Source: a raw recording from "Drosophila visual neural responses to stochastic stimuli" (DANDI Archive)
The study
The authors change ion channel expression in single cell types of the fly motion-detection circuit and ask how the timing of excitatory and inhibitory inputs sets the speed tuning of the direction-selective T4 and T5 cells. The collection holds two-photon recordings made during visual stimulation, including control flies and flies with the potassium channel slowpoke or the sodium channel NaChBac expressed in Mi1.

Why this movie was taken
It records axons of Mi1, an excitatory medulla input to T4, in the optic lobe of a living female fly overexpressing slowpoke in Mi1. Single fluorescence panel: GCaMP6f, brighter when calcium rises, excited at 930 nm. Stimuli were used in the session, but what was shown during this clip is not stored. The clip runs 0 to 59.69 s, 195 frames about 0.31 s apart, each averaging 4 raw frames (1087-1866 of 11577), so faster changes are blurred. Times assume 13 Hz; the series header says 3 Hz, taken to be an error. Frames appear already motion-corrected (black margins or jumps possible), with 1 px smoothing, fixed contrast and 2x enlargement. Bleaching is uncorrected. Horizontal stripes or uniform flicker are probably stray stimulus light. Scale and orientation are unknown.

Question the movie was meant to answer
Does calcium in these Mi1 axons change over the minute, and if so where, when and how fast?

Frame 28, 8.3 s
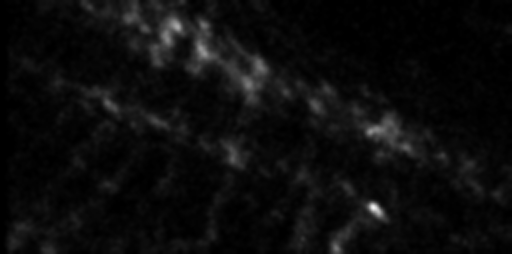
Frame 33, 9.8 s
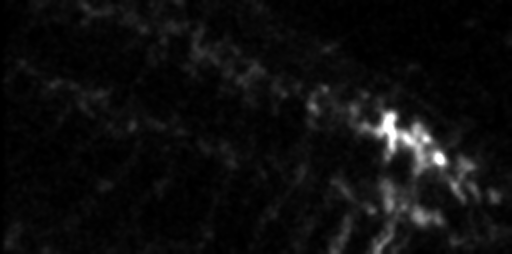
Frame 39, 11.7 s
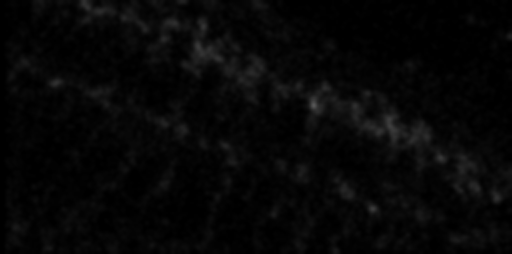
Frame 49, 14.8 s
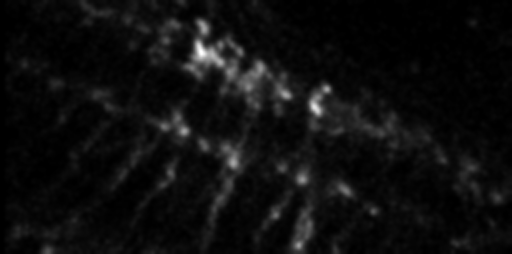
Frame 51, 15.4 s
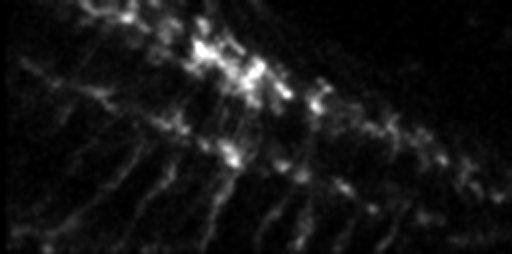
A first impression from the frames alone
One Mi1 cell responds out of step with the columns around it, as if it sampled a different part of the visual field. Frames: the varicosity is among the brightest structures at 8.3 s, when the late-flank band is only modestly active. It barely joins that band's surge at 9.8–10.2 s. It lights late and outlasts the flank at 16.0–16.9 s, stays weak at 23.4 s while the flank is strong, then fires almost alone at 24.9–25.8 s. In all three dark-background epochs it follows the centre and then the opposite flank, although it lies on the other side of the centre. Established: neighbouring Mi1 cells should sample neighbouring points in space. Inference: features moving along different directions across the two-dimensional column lattice, seen here as one slice, could produce this order if the cell lies off the row of its neighbours. A displaced receptive field, a retinotopic wiring error or an off-target labelled cell would be less ordinary. A purely OFF cell is unlikely, because no rise follows the flank's clearance at 11.4 s and the cell takes part during the light step and flicker.

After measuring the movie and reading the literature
One fly Mi1 column responds on its own schedule
In one fly's motion-vision circuit, one column of light-responsive terminals lit up well out of step with the columns beside it in two of three bursts of activity; it may have seen a different piece of a patchy stimulus, but the stimulus record needed to prove this is missing.

The test that would decide the cause, mapping this column's receptive field against its neighbours, cannot be run: the stimulus is not stored and there is no z-stack. The test I could run, looking for the same three-epoch timing in a second fly, came out against the simplest reading (0 of 75 regions within 1.5 frames).

Seen. Mi1 cells repeat once per column and should view neighbouring points (established knowledge; PMC5435463). Here one bright column of 50 regions in one movie (plus one very dim region) is out of step with every neighbour; 0 of 75 are in the second fly. It is well off in 2 of 3 epochs: 1.5 s before the flank's second surge in the first, 2.1 s after it in the third; in the second it is only 0.3–0.5 s late. Once the surrounding ring is subtracted it shows nothing at the flank's surges at frames 20 and 34, and responds at 17.6, 26.8 and 26.6 SD at its own times. It follows the centre and the opposite flank in 3 of 3 epochs. It is an ON responder that tracks its neighbours in flicker in both halves (r 0.95, 0.91 with the adjacent arbor). That it is one cell is inferred: a third correlated patch lies slightly to the side.

Could processing produce it? Averaging four raw frames blurs 0.31 s, which could account for the epoch-2 lag but not for steps of 5–7 frames. Clipping is excluded: an unsaturated rim and neurite peak at the same frames. The spot stays within about 2 px. The single optical slice does matter: a column one row off could look like an in-row neighbour, and overlapping columns could merge. The one-minute excerpt holds only three dark epochs, so chance stimulus layout is poorly sampled.

Untested cause. I favour a patchy moving stimulus seen by an ordinary column at a domain border (about 60%), because the second fly, with synchronous stray light, has 4–6-frame steps between adjacent columns. Against it, those steps bound multi-column blocks, and the cell matches 24 of 75 regions in epochs 2 and 3 but none of these in epoch 1. The shared time sum near 137 (63 of 72 regions there; 1 of 42 here) may be coincidence. A displaced receptive field (15%), an off-target cell (10%) and an oblique or merged column (10%) remain.

No claim extends beyond this column. Four other movies, including the control, lack the dark epochs, so frequency and any slowpoke effect are untested. The source paper was unreadable. The nearest paper opened is Tm9 variability (PMC10882054); only a candidate odd Mi1 column is left as new.

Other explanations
Displaced receptive field (wiring error or axon shifted by a column or more), about 15%. For: one isolated column; order behind the left flank in 3 of 3 epochs; no match in the second fly (0 of 75). Against: centre-to-left delays 4.5, 0.6, 2.8 and left-to-cell delays 3.5, 3.0, 2.4 frames do not scale, so it is not simply the next point on one path; no receptive-field map.
Off-target labelled non-Mi1 columnar cell, about 10%. For: unusually bright thin-row varicosity; odd dark-epoch timing. Against: same ON sign and flicker trace, column-like shape. Tm3-like ON cells would pass those tests, so not excluded.
Oblique column or two superposed cells, about 10%. For: the third correlated patch at x 397–411; in the second fly a neurite at (373,231) fires at 28.5/57.0/80.0 below a band block at ~32/60/85.5 and runs obliquely to the neighbouring domain. Against: neurite, varicosity and near arbor line up.
Pure OFF cell, under 2%: against it, the light-step rise and positive flicker kernel.
Artefact, about 2%: see full report.

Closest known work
Nearest: PMC10882054 (opened at passages): Tm9, a columnar retinotopic cell, varies between columns in receptive-field size, temporal response and inputs. Same: one column can differ from its neighbours. Differs: OFF-pathway Tm9, not Mi1, and not a shifted field. Left as new: a single candidate out-of-step Mi1 column, cause unknown.
PMC5435463 (opened at passages): Mi1 cells can be readily assigned to specific columns. Same cell; anatomy only, no odd Mi1.
PMC6823504 (opened at passages): Mi1 voltage and glutamate filters from single-cell regions at ~13 Hz. Same cell; full-field stimuli, so blind to displacement.
PMC3691217, PMC4482733 (not opened; search openings only): photoreceptor targeting in development, not single-cell physiology.

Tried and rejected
Spill-over: rejected (core/ring, ring subtraction). Clipping: rejected. OFF polarity: rejected. Simple continuation of one sweep beyond the left flank: delays do not scale. My earlier claim that the cell fits a timing family of the second fly: withdrawn, 0 of 75 match in all three epochs. Singleton in the second fly: not found by the neighbour test (0 of 75). Low neighbour-correlation regions in flicker in other movies were not examined individually.

